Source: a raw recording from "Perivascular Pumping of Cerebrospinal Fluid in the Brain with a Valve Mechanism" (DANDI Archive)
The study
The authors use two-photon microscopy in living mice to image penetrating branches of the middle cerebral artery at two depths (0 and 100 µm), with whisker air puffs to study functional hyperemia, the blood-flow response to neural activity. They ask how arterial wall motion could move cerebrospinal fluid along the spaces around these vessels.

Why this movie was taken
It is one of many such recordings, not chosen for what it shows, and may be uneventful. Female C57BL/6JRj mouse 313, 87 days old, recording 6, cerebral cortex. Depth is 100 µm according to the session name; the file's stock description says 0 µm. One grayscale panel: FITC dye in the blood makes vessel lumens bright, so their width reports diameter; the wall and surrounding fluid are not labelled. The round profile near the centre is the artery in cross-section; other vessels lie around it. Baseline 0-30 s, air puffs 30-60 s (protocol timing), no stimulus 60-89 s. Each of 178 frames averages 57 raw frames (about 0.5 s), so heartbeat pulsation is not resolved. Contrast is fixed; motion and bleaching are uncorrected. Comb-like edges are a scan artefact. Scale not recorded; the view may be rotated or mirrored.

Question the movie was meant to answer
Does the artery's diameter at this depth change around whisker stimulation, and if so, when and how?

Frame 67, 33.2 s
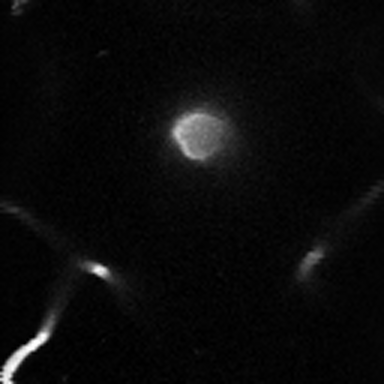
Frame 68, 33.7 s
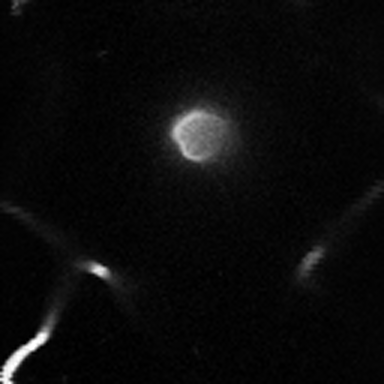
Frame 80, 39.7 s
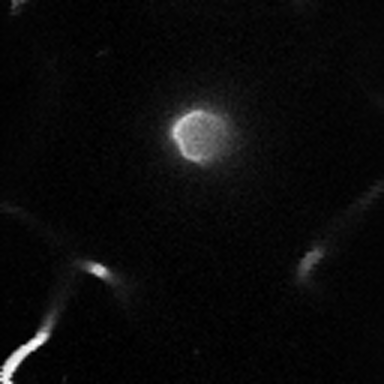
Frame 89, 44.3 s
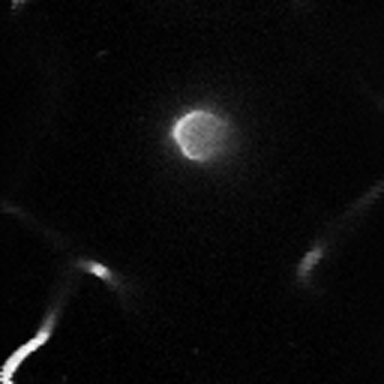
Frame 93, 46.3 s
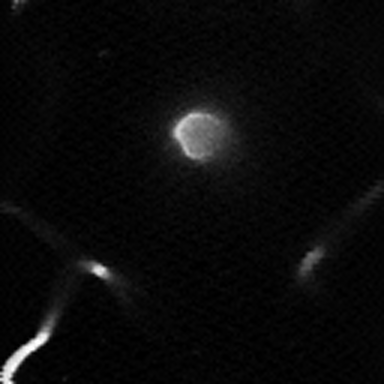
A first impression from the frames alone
One continuous stimulus gives separate, unevenly spaced dilation waves instead of a plateau. Seen: after a flat baseline (scatter below 1% in the notes), the lumen peaks near 35, 41, 52 and 63-64 s at about 16, 19, 18 and 14% above rest. Known: sustained whisker stimulation usually gives an early peak and a plateau or late phase, and averaging trials would smooth out waves. Inference: smooth muscle may be receiving discrete dilator events (arousal, whisking or running bouts, bursts of neural drive), or the stimulus may switch on vasomotion in a previously quiet wall. The notes report that the last two peaks recur within about half a second in a second deep recording from this mouse, which suits stimulus-linked events. Each wave would pump perivascular fluid again if the outer wall follows, so one puff train could act as several pump strokes.

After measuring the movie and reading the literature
One whisker stimulus, several separate artery dilations
In all three recordings opened from one mouse, but in none of three from other mice, a brain artery swelled and shrank three or four times during and just after one 30-second run of whisker air puffs, and only the first swelling came at the same time in all three.

The cause is untestable here: there is no puff-free movie, puff log or record of behaviour, neural activity or wake state. What can be said concerns diameter.

The artery does pulse slowly in several steps. At rest the lumen varied by 0.74%. After puffs began it widened four times, peaking at 35.2, 41.3, 51.8 and 62.9 s at about 17, 18, 18 and 14% above rest. Between waves it narrowed to about 11, 5 and 6%. The first two are partly fused: after smoothing, the first stands only 4.9% clear. The last falls after the nominal end of stimulation. All sectors move together. Brightness does not follow diameter in this movie, and neighbouring vessels shift only about a pixel, though sharpness in one patch varies with diameter. Frame averaging passes at most 5% of an aliased pulse or breath.

Three or more waves appear in 3 of 3 recordings of this mouse and 0 of 3 from others: mouse 310 gives one onset dilation, mouse 311 an onset peak and a small late rise, mouse 307 two bumps on a drifting baseline. Events of at least 5% prominence all lie between 30 and 66 s; smaller ones (3 to 5%) also occur before and after.

What sets the timing? The onset step is present in 6 of 6 movies, and at 35 s the three recordings agree at 14.8 ± 0.8%. At 41 s the mean is 8.4% with SD 6.4%, so their average resembles a peak and an uneven plateau. The last two peaks match between the deep recordings, as the first reader noted, but p runs from 0.03 to 0.21 with tolerance and from 0.15 to 0.53 once the surface recording joins. Puff-locking at depth is thus neither shown nor excluded. The 63 s wave could answer puff end, but only 2 of 6 movies step up there.

My reading, an inference, is evoked or unmasked vasomotion near 0.1 Hz, or repeated neural or arousal drive. Tissue motion follows diameter at zero lag with no leading jerk, which weakly disfavours running; half-second averaging could hide it. Pump strokes remain untested.

The nearest paper opened is PMC9780254: two-phase hyperaemia to 30 s puffs, averaged, with running at onset and offset. Left as new are three or four waves in single recordings, variably timed, in one mouse. The source paper could not be opened. Next: single-trial traces from every recording, with puff, whisker and locomotion logs.

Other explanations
1. Later waves locked to puffs. For: 2 of 3 later peaks of recs 4 and main agree within about 0.5 s; circular-shift fraction 0.04 for 38-74.5 s; random-placement p is 0.03 to 0.07 at the tightest tolerance (0.55 s), 0.06 to 0.12 at 0.75 s and 0.09 to 0.21 at 1 s. Against: 0.18 within the stimulus; negative correlation with rec 7; p = 0.15 to 0.53 with all three. Depth is confounded: recs 4 and main are deep, rec 7 is superficial. About 0.3.
2. Off-response or startle at puff end for the 63 s wave. For: step of +6.9 and +13.0% in main and rec 4; running at stimulus onset and offset is published (PMC9780254). Against: step is -0.9 to -4.6% in the other 4 of 6 movies, although rec 7 was falling from a 57 s wave. About 0.35 for that wave.
3. Running, whisking or arousal bouts. For: known to dilate arterioles. Against, weakly: tissue motion is small, smooth and follows diameter at zero lag (derivative correlation 0.85 and 0.83) with no leading jerk; 0.5 s averaging hides brief jerks. About 0.3.
4. Focus or motion artefact: whole-circumference change of about 18% with small in-plane shifts. About 0.03.
5. Averaging artefact: averaging 57 frames could alias heartbeat or breathing to a slow beat, but passes only 1 to 5% of such a signal. About 0.01.
6. Interrupted puff delivery: untestable. About 0.1.

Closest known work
Nearest: PMC9780254 (opened): awake mice, 30 s whisker puffs, penetrating arterioles. Same: more than one component, early peak within 5 s; two smooth-muscle calcium drops; running at stimulus onset and offset; endfoot calcium locked to onset and offset. Differs: averaged traces, two phases. Left as new: three or four waves in single recordings, with later waves differing in time between recordings.
PMC11023696 (opened): awake mice; spontaneous vasomotion in short phases without a narrow frequency; visually induced vasomotion locks to a 0.25 Hz stimulus. Differs: periodic drive; it cites van Veluw 2020 for sensory-enhanced vasomotion (not opened).
PMC7441569 (opened): models fluid exchange per dilation and shows tissue displaced by dilating arterioles. Differs: single brief event.
PMC9010417 (opened): locomotion adds to the whisker-evoked response roughly linearly. Differs: wide-field.
PMC12567072 (opened): later paper from the source group; treats functional hyperaemia as about 0.1 Hz oscillation.
PMC12096159 (opened): spontaneous pial vasomotion; no evoked wave trains.

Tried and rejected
Threshold choice (40 to 60%) did not alter the waves. Dye brightness, duplicate frames, in-plane drift and aliasing by frame averaging were rejected as causes. Neighbouring patches shift the same way, -0.6 and -1.2 px in x, so the motion is not a purely radial push by the artery. The match of the last two peaks in two deep recordings was reproduced, but its significance depends on tolerance (p = 0.03 to 0.21) and is lost when rec 7 is added (p = 0.15 to 0.53). A general off-response was rejected: 2 of 6 movies. Ten searches, including by title, did not return the source paper or a single-trial account of the same waves (31 and others).

